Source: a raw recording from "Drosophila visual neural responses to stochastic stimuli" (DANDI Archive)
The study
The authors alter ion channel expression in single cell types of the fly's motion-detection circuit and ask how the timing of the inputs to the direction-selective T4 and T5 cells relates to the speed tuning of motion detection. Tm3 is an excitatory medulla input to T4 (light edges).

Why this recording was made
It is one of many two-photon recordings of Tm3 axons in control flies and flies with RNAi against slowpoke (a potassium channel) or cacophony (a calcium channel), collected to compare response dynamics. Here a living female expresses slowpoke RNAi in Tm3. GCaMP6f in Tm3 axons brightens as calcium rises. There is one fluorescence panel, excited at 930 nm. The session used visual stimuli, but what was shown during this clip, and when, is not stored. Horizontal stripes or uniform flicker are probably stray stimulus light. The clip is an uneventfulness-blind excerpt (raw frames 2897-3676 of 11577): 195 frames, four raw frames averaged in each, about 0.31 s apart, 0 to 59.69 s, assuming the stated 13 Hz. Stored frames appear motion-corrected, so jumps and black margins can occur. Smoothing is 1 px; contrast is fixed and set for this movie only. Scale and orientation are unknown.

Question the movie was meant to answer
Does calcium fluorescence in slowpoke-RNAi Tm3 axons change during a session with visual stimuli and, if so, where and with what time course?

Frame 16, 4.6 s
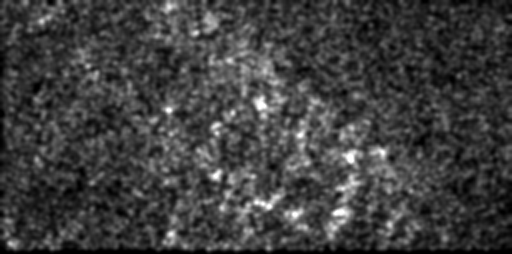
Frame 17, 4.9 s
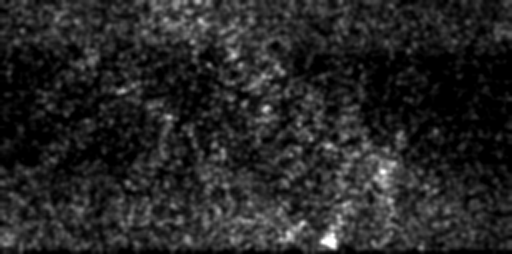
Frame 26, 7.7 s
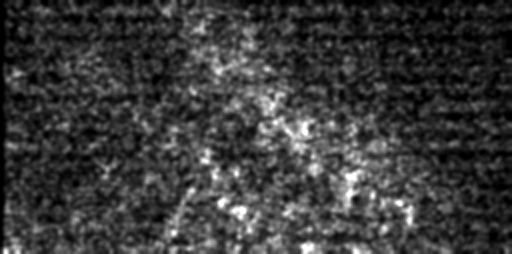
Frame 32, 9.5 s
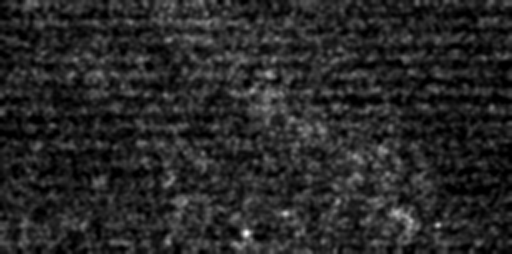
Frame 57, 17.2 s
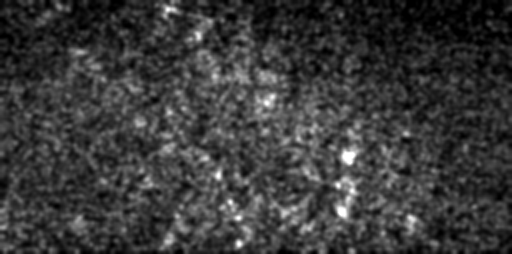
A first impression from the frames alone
Tm3 calcium is strongest at the end of each fluctuating-light phase rather than at its start. Seen: in all six cycles the terminals are at or near their strongest as the stripes return (about 7.7, 17.5-17.8, 28.0, 37.8-38.2, 48.0 and 57.8-58.2 s), then fall. The light sequences within the phases look different: cycles 1, 2 and 5 open with a near-dark frame, cycle 3 opens brighter. A single shared light step therefore does not easily explain the common late peak. Known: a sudden rise in visual contrast often makes gain fall with time, so a growing response is the less expected direction. Inference: calcium may accumulate, disinhibition may build slowly, or the jump to steady light may itself be an ON transient. Reduced BK current could add to accumulation, but there is no control here.

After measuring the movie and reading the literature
Fly neurons glow brightest as flicker stops
In this fly's Tm3 visual neurons, calcium was at or near its highest around the moment flickering light turned steady in 6 of 6 cycles; one of five other flies, carrying the same potassium-channel knockdown, did something similar, but another with that knockdown did not and the control fly barely responded, so the cause is untested.

Two things must be said first. The tests that could settle cause (stimulus log, many repeats, a responsive control, no final step) cannot be run here. And in this movie the timing cannot separate "at" from "after" the switch: moving the assumed switch 0.3 s later, one stored frame, cuts post > pre from 5/6 to 1/6 cycles.

Tm3 carries light-increment signals to T4. The reader said that Tm3 calcium in this slowpoke-RNAi fly is strongest at the end of each fluctuating-light phase. The pixels agree. Stripe power gives 5 s flicker / 5 s steady cycles. With background removed, the signal is at or near its maximum as stripes return in 6/6 cycles, late flicker exceeds early in 6/6, and the early-grey bin is largest in 5/6. The rise is shared by 98% of 41 ROIs, terminal-shaped, and not tied to movement. Averaging four frames blurs the switch but cannot make the slow rise.

Two phenomena must be separated. The slow rise is common: 6/6 cycles in two more slo flies and one cac fly; the other cac fly shows it in 1/6. The control clearly responded in one complete phase, which grew, and in a larger truncated one, which fell after 2.5 s. A fixed-gain model with about 2 s of memory does as well as one with growth, so accumulating gain is not needed.

The peak at the switch is rarer: 2 of 6 flies, both slo. In slo 3329 the maximum after the flicker beats the flicker maximum in 5/6 cycles, about fourfold in two, and is plain by eye. A pulse at the switch improves held-out prediction more than any of 300 random-phase placements in both flies. But cac 3285, without a visible peak, passes the same test with a small gain, and slo 3329 falls below the model in two cycles. Slo 2368 has no peak (0/6), even in three cycles whose light matched three of this fly's. In another matched pair, however, the cycles rank alike, so the light sequence contributes.

My reading (inference): slow integration plus an ON-like or release-from-suppression transient at the return of steady light, in weakly driven flies. Indicator saturation may mask it in the bright ones. BK loss is not supported.

The record is silent on this; the paper could not be opened. The nearest paper opened, PMC13211874, shows feedback inhibition limiting full-field ON responses in T4 and Mi1, not a flicker-end peak in Tm3.

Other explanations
1. The particular light sequence with fixed gain. The fixed-gain model reproduces the slow rise but underpredicts the switch in 5/6 main cycles. Main cycles 0-2 and slo 2368 cycles 3-5 had matching stray light (r 0.85), yet post minus last quarter is -14, +30, +32 here against -144, -556, -172 there. For: in the pair slo 3329 / cac 3285 (r 0.59-0.65) the three matched cycles rank alike (454, 9, 291 against -96, -426, -258). Sole cause about 20%.
2. Gain growing during flicker. For: late > early in 6/6 cycles of four movies. Against: no gain in fit; residual slopes in main 4 positive, 2 negative; cac 3085 declines in 5/6; the control's biggest response falls after 2.5 s. About 15%.
3. BK loss. Against: slo 2368 lacks the end peak (0/6), cac 3285 has the slow rise (6/6); no usable control. About 12%.
4. Indicator saturation hides the peak in the bright flies slo 2368 and cac 3285. Possible; but cac 3085 is dim (416 raw units) and lacks it. About 25% as a contributor.
5. Projection, averaging or excerpting. There is no z-projection; four raw frames are averaged, which blurs the switch by 0.31 s and can decide "before" or "after", but cannot create a rise of about 5 s shared by terminals. The excerpt limits the count to six cycles. Display clipping hardly affects it (0.03% saturated, 2.5% black). As the whole cause under 5%.
6. ON step from a dark final second. Rho of post-minus-last-quarter with last-second light: main +0.2, slo 3329 -0.77, slo 2368 -0.54, cac 3085 -0.94, control -0.3, cac 3285 -0.2. Expected sign in 5/6 movies but not in this one.
7. Behavioural state. Untestable; the control's sudden late responses show that responsiveness changes.

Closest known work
PMC13211874 (opened, passages) is the nearest: silencing feedback neurons C2/C3 enhances T4 full-field ON responses, with a later, slower ON response after C3 block; C2 silencing disinhibits Mi1. Same: inhibition limits ON-pathway responses to full-field light. Differs: flashes, T4/T5 and Mi1. Left as new, if it holds: a Tm3 calcium peak when random full-field light gives way to steady grey, in 2 of 6 flies.
PMC11450186 (opened): luminance gain control in Tm cells; my search words hit only a genotype list, so it was not assessed further.
PMC8371135 (opened, passages): Tm9 calcium falls to ON bars in 0.5 Hz flicker; Tm3 appears as a T4 input; no offset peak in the passages read.
PMC7485980 and PMC4443275 (search openings only): serotonin and octopamine modulation in fly visual neurons.
Work on temporal contrast adaptation in fly direction-selective circuits is a recalled lead; it was not found and a guessed id did not open.

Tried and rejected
Luminance alone: held-out R2 0.40 (main), 0.16 (slo 3329). Single slow integrator: 0.59 (main, tau 3 s) and only 0.29 (slo 3329), so it is not better than lags. Growth term: no gain. Motion or focus: phase-locked shift under 1 px in main; up to about 2 px in cac 3285. Two main frames had registration shifts over 10 px. Last-second luminance: not predictive in main. Same-noise comparison with control (r 0.69): uninformative, as the control was silent there for most of the stretch. Placebo pulses and switch-time shifts; the second weakens "after" to "at" for this movie. Luminance is a stray-light estimate at 0.31 s, perhaps contaminated by fluorescence.

